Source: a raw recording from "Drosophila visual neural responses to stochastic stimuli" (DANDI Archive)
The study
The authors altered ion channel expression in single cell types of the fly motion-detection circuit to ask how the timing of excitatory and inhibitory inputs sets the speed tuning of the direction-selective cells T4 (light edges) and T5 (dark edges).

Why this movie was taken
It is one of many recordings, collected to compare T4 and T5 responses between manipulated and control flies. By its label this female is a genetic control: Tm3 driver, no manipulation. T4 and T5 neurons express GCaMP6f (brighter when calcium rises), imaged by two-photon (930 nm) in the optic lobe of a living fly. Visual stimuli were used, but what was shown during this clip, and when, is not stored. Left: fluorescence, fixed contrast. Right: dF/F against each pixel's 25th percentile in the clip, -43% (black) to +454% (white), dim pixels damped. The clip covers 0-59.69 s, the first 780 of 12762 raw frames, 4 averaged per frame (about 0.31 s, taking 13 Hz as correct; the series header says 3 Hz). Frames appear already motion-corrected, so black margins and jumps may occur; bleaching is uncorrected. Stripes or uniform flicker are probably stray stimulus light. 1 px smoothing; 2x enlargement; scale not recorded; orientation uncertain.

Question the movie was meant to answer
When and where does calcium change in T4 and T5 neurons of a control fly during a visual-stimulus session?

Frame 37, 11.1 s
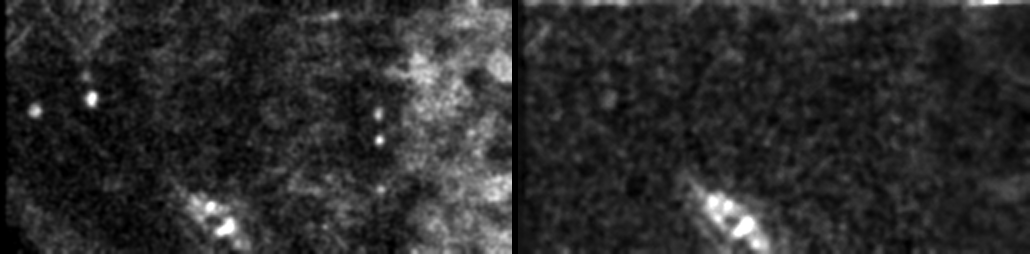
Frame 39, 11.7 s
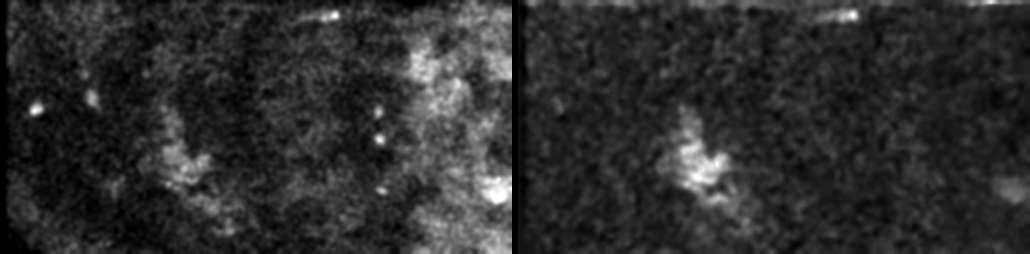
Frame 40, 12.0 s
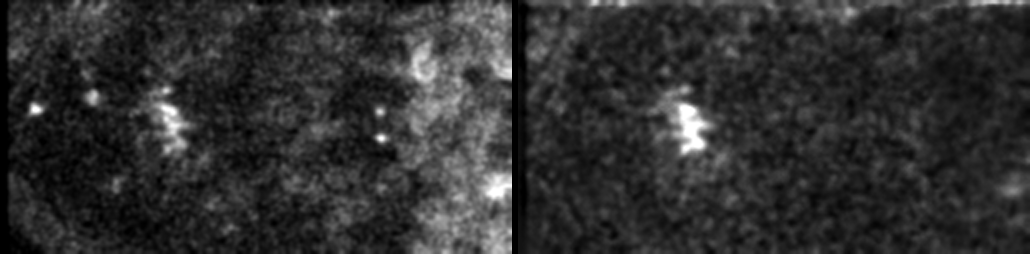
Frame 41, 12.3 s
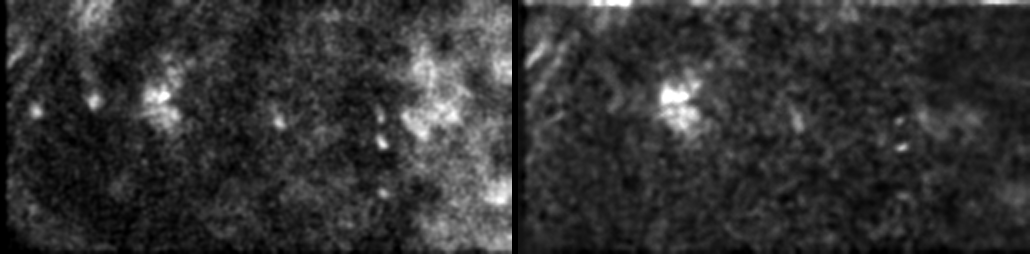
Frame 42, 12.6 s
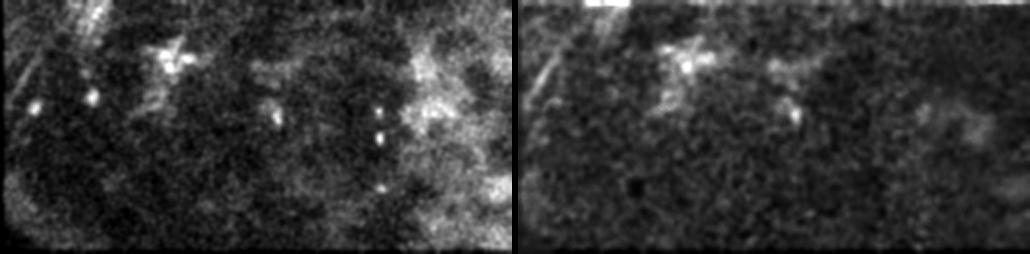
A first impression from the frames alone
The oblique fibres respond twice in the first light sweep but in one main episode in the reversed sweep. Seen: fibres brighten at 9-10 s and again, more strongly, at 12.3-12.9 s. In the third wave they are near saturation at 33.5 s and still bright at 34.2 s, but dark at 35.4-37.2 s. Inference: if the edge reversed, the 12.9 s episode matches 33.5 s in mirrored time and so occurs for both directions, while a mirror partner of the 9-10 s episode, expected near 36-37 s, is missing. The bundle may mix neurites driven in both directions with direction-selective ones looking at the starting side. It would then report both tuned and untuned compartments in one view.

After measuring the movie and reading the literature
Fibre bundle flashes twice one way, once back
In one fly, thin fibres carrying motion-cell signals lit up at two times as a light edge swept one way but at only one time when it swept back, most simply because the bundle packs together fibres with different preferred directions and viewing positions.

First, what could not be tested. The clip holds one reversed sweep, so the missing episode cannot be averaged over cycles, and no marker separates T4 from T5. A change of focus is not excluded. The claim below covers about five distinguishable fibres in one fly.

The observation holds. An oblique bundle brightens at 9.2 and 12.9 s in a first light sweep, at 33.8 s in a later one, and not at 36-39 s. Against a null from quiet stretches, 6 of 8 segments respond early in the first sweep, 7 of 8 in the main reversed episode and 0 of 8 in the expected mirror window; 5 of 8 respond again at 57-59 s. Pixels chosen from that later event alone show the 9.2 s event (z 14.7) and no mirror partner (z 1.3).

The inferred reversal is well supported. Lobula plate wave times at seven heights sum to 46.2-47.1 s, and the active band shifts sideways at 5 of 7 heights, as expected of layers with opposite preferences.

The suggestion of tuned and untuned compartments is only half supported. Cross-fibre profiles show that the early fibre f1 is not the one lit later: its peak is 6-8 px from the late and reversed peaks. Lower down, at f1b, the reversed peak is 10 px away. A second fibre, g3, responds only late in the first sweep (317 against 15). These two are resolved as favouring the first direction. One thick fibre, f2, has both responses at the same place within registration error of up to 5 px, so it may be one two-way fibre or two neighbours. The left fibre g1 is unresolved.

Electron microscopy provides an ordinary account: chiasm bundles mix neurites of many columns, and a T4 cell's body fibre and axon cross separately (PMC6797552). That mechanism is inferred, not measured here. Averaging and smoothing could merge neighbours and imitate a two-way fibre.

Several measurements go against a simple story. Depth-sensitive blobs change together with the early episodes, although a structural index is similar at 57-59 s and in the mirror window. In the left bundle the reversed pattern matches the early map better than the late one, against the reader's pairing. Of three other movies with measurable fibres, one repeats the early episode, weakly, and two do not. A blind detector failed its positive control and says nothing.

The source paper could not be opened; its abstract does not address these fibres. Nine searches found no functional study of them. The likely reading is known T4 tuning in mixed fibres.

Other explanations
Likelihoods overlap and need not sum to 100.

1. Focal shift hides the mirror event (about 15-20%). For: two blobs that trade brightness with depth are in the same state at both early episodes (upper/lower 331/102 and 260/127) and a different one in the mirror window (210/196). The second early event is smaller. Against: a structural index at A2 (-0.13) is near that of the mirror window (-0.21), and the early event is visible then. My former argument that f1b responded in B in the same focal state is withdrawn: a check shows that B signal belongs to a displaced neighbour.

2. A truly two-way fibre (about 6-8%). For: f2 late-A and B peaks coincide within error. Against: other apparent two-way pixels (f1, f1b) resolve into neighbours.

3. Same delay after sweep onset, not a mirror (about 15%, left group only). Predicts 33.4 s against 33.8 s; frames are 0.31 s apart. In the top bundle the B map matches late A better (0.62 against 0.24); in the left bundle it matches early A better (0.54 against 0.24). The second goes against the reader's pairing.

4. Adaptation after the B response (about 5%). Early A did not prevent larger late A.

5. Stray light or motion (under 3%). Background was subtracted, signals are fibre-shaped and recur.

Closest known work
Nearest: PMC6797552 (opened by passages), EM of the second optic chiasm. Same: bundles mix columns; T4 cell-body fibre and axon cross separately. Differs: anatomy only. What is left as new is a functional glimpse of such fibres in one fly.

PMC5582866 (passages). Same: T4/T5 subtypes with opposite preferences in lobula plate layers 1 and 2. Differs: responses measured in the layers.

PMC8769539 (passages). Same: GCaMP6f in T4/T5, moving ON and OFF edges. Differs: axon terminals; no chiasm fibres in the passages returned.

PMC5047565 (opened, but only its abstract and part of its reference list seen). T4/T5 terminal responses to diagonal motion; no chiasm data seen.

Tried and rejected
- Averaging over many cycles per fibre: the decisive test, not possible in a 59.7 s clip.
- Separating T4 from T5, or a neuropil marker: not available.
- Calling pixels active in both sweeps 'both-way': rejected for f1 and f1b by cross-fibre profiles.
- Using f1b and g1 as same-focus controls: withdrawn (f1b is spill, g1 unresolved).
- Blind whole-frame detector of repeatable early fibres: failed its positive control. It picked up one spot in the main movie that is not a fibre of the bundle and is active in the mirror window (x465, y20; z 7.1, mirror 6.8), and one in rec_15982352 (x311, y41; z 10.3, mirror 2.1), neither identified.
- Registration: vertical agreement r 0.69, horizontal 0.21; residual errors up to about 5 px.
- Processing: four-frame averaging and smoothing can merge neighbouring fibres and so create 'both-way' pixels. They cannot readily remove a mirror event as large as the early one. I used the fluorescence panel, not dF/F. The excerpt limits B to one sweep.

